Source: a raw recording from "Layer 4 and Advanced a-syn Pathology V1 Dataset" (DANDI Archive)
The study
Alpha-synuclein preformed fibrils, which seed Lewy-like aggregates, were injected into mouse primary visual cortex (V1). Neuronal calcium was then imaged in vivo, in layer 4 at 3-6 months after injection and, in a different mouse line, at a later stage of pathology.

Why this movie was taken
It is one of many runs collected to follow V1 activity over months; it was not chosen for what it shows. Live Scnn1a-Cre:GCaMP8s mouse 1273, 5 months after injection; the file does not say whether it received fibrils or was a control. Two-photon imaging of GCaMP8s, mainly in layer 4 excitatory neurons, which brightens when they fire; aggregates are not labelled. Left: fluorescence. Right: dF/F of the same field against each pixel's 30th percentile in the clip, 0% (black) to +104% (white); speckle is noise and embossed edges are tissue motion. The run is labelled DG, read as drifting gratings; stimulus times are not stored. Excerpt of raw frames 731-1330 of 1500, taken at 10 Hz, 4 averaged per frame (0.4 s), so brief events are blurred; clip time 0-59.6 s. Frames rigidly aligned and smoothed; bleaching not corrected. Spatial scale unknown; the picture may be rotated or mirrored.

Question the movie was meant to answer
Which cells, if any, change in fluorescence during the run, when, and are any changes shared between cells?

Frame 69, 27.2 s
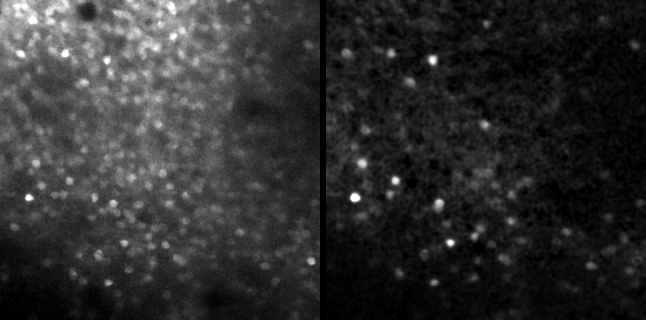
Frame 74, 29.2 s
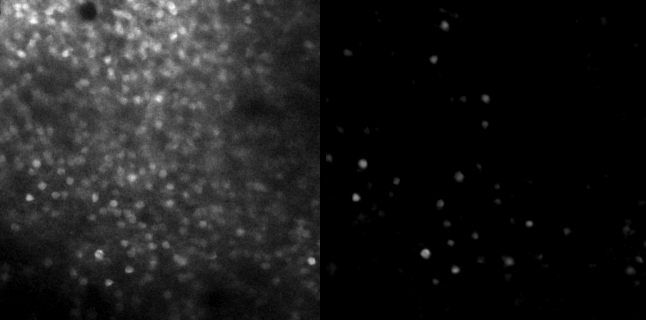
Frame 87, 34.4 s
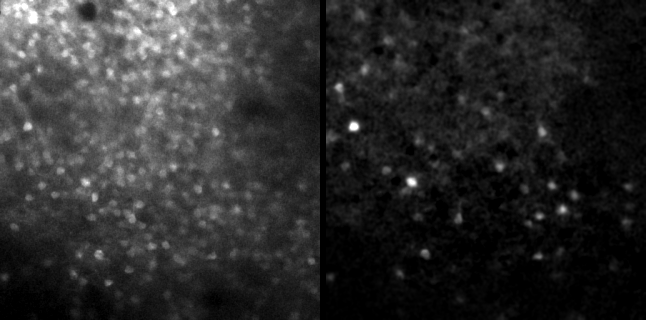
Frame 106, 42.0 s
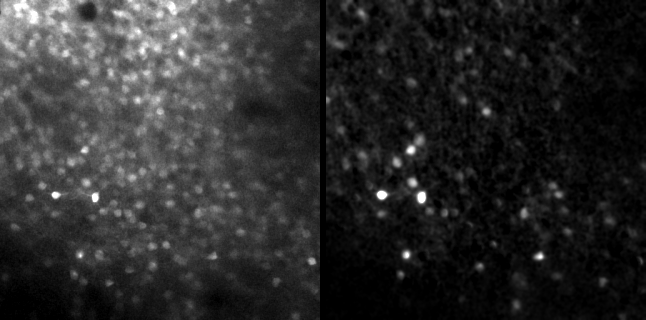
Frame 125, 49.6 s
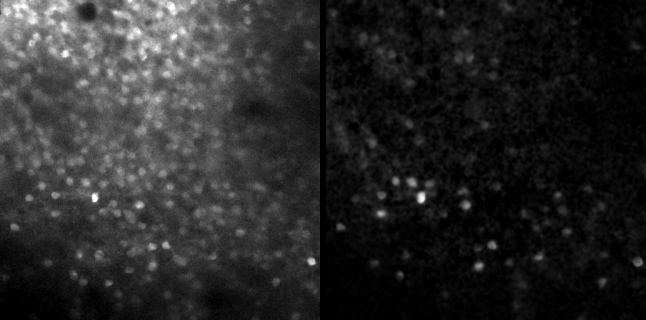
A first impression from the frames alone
Part of an ensemble seems to return about 29 s later, against the idea that neurons only rejoin with new partners. Seen: at 23.6-25.2 s the brighter opening-pair cell, a neuron near the sparse margin, two close somata and a more distant soma are visible together in dF/F. At 52.4 s cells at the same positions are visible together again, and the first two stay lit at 54.4 and 56.0 s. Other cells differ: the brightest neuron of 23.6 s is not prominent at 52.4 s, and the long-burst neuron is added. The notes do not link these two sets. Inference: the recurrence could reflect a repeated grating direction or a spontaneously re-entering ensemble. Identity was judged by position on contact sheets, and with dozens of active cells some overlap is expected by chance.

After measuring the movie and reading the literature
Three visual neurons fire together twice
In a one-minute recording of mouse visual cortex, three of five nerve cells picked by eye lit up together at about 24 seconds and again at about 52 seconds, but across the whole field the overlap between those two moments is hardly more than chance.

Layer 4 neurons of mouse visual cortex were filmed during a run labelled as drifting gratings. The first reader saw five cells bright at 23.6-25.2 s and again at 52.4-56 s, with other companions changing. The decisive test, alignment to stimulus order over the full run, cannot be done: the order is not stored and 60 of 150 s were supplied.

Three of the five cells do return: the opening pair's brighter cell, the sparse-margin neuron and the cell nearer the dense tissue. Each is well above noise in both windows and near baseline from 32 to 46 s, at positions matching within 0.8 px. One adjacent soma returns weakly and the other does not; they blur together in the dF/F picture. The brightest early cell is absent later, as the reader said. The bouts last 8-10 s, so 29 s is not a measured interval.

For the wider population the evidence is mostly negative. Ten of 30 early-active cells are active again, with eight expected (p 0.22). The exact windows correlate at r 0.054 (p 0.22). Overlap exceeds expectation in all 18 settings of baseline, threshold and window, but is significant in only five. On the positive side, a template from 22-29 s, a window I chose after seeing the traces, has its best distant match at 51.6 s, with p 0.014-0.042 under stricter shuffles, and left, right, odd and even cells agree. Without the ten shared cells nothing significant remains (p 0.26). The reader's proposed single-cell shift gives p 0.001 but destroys shared timing.

The cause is untested. I favour visual tuning narrowly over chance: a 4.0 s rhythm, probably a stimulus cycle, is present in neuropil in five of six movies, and layer 4 cells are broadly tuned. Against this, returning cells are no more rhythmic than others (4 of 10 against 100 of 204), the five named cells are not rhythmic, and change points do not align across movies. Running or a spontaneous ensemble remains possible.

Motion, frame repetition or four-frame averaging cannot readily produce the three cells' long bouts. The baseline percentile and the short excerpt do affect the population result.

One of five other movies shows recurrence beyond an identity shuffle, at a 16 s lag, and one is borderline. Injection status is unknown, so nothing can be said about alpha-synuclein. Partly renewed V1 ensembles are already published (PMC8376248). This is a minor, ordinary observation.

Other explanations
1. Chance coincidence plus selection by eye (about 36%). For: 10 shared against 8.0 expected (p 0.22); exact windows r 0.054, p 0.22; 13 of 18 overlap settings not significant; cells chosen after looking. Against: overlap exceeds expectation in 18 of 18 settings; the 22-29 s template gives p 0.014-0.042 with the same peak in left/right and odd/even halves.
2. Spontaneously re-entering ensemble, or a behavioural state such as running (about 15%). For: long bouts, named cells lack the 4 s rhythm. Against: 20 of 30 early cells do not return. No spontaneous run, running or pupil data, so untested.
3. Imaging or processing artefact (about 1% for the three cells). Rigid alignment leaves up to 0.35 px; centroids match; unsubtracted traces give the same peak. Four-frame averaging cannot create bouts 8-10 s long. The 30th-percentile baseline and threshold do change the population overlap and its p value, and a 60 s excerpt leaves only two bouts to compare. Crosstalk accounts for the claimed second adjacent soma.
4. Alpha-synuclein pathology: not testable; injection not stated, aggregates unlabelled.

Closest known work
Nearest: PMC8376248 (keyword passages read), layer 2/3 V1 ensembles in awake mice. Same: population vectors compared over time, ensembles that recur and keep part of their cells. Differs: layer 2/3, one grating direction, sessions of minutes to weeks, many repeats. What is left as new here is at most the layer, the mouse line and the seconds-long lag, and the recurrence itself is not established.
PMC8397766 (keyword passages read): V1 cells respond stably to an ordered 12-direction sequence repeated 8 times. Differs: stimulus times known, 2 s gratings with 4 s grey.
PMC7092962 (keyword passages read): about 90% of layer 4 neurons respond to gratings, bandwidth 42.6 deg, so overlapping groups are expected. No ensembles.
PMC8643497 (keyword passages read): fibril-seeded mice, somatosensory cortex; pairwise correlations raised during whisking. No ensemble recurrence found in the passages read.
PMC11015011 (abstract only): ensembles under visual stimulation in V1. PMC12685297 (abstract only): repeated sounds activate differing ensembles in auditory cortex.

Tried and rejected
- Lag-averaged similarity with single-cell circular shifts: wrap-around artefacts, including a spike at half the clip; not used. Similarity is not raised at 28-29 s.
- Maximum over all lags with a wrap-around null: invalid (p about 1.0); replaced by 16-40 s lags and identity shuffles.
- Fisher tests (7 shared against 1.6, p 0.0002; 7 against 2.3, p 0.003): ignore that strong cells cross threshold more often; superseded by stratified shuffles.
- Spearman correlation of the two windows: 0.10 (p 0.14) for the reader's, 0.26 (p 0.0002) for 22-29 vs 51-57 s; treats cells as independent.
- Block similarity without the named cells: still p 0.024 on the lenient null, but p 0.26 without the 10 shared cells on the identity shuffle. My first report counted survival of the peak after removing those 10 as support; withdrawn.
- Common change-point clock across movies: not found.
- Intervals between a cell's bouts: broad over 24-44 s, no 28-30 s peak.

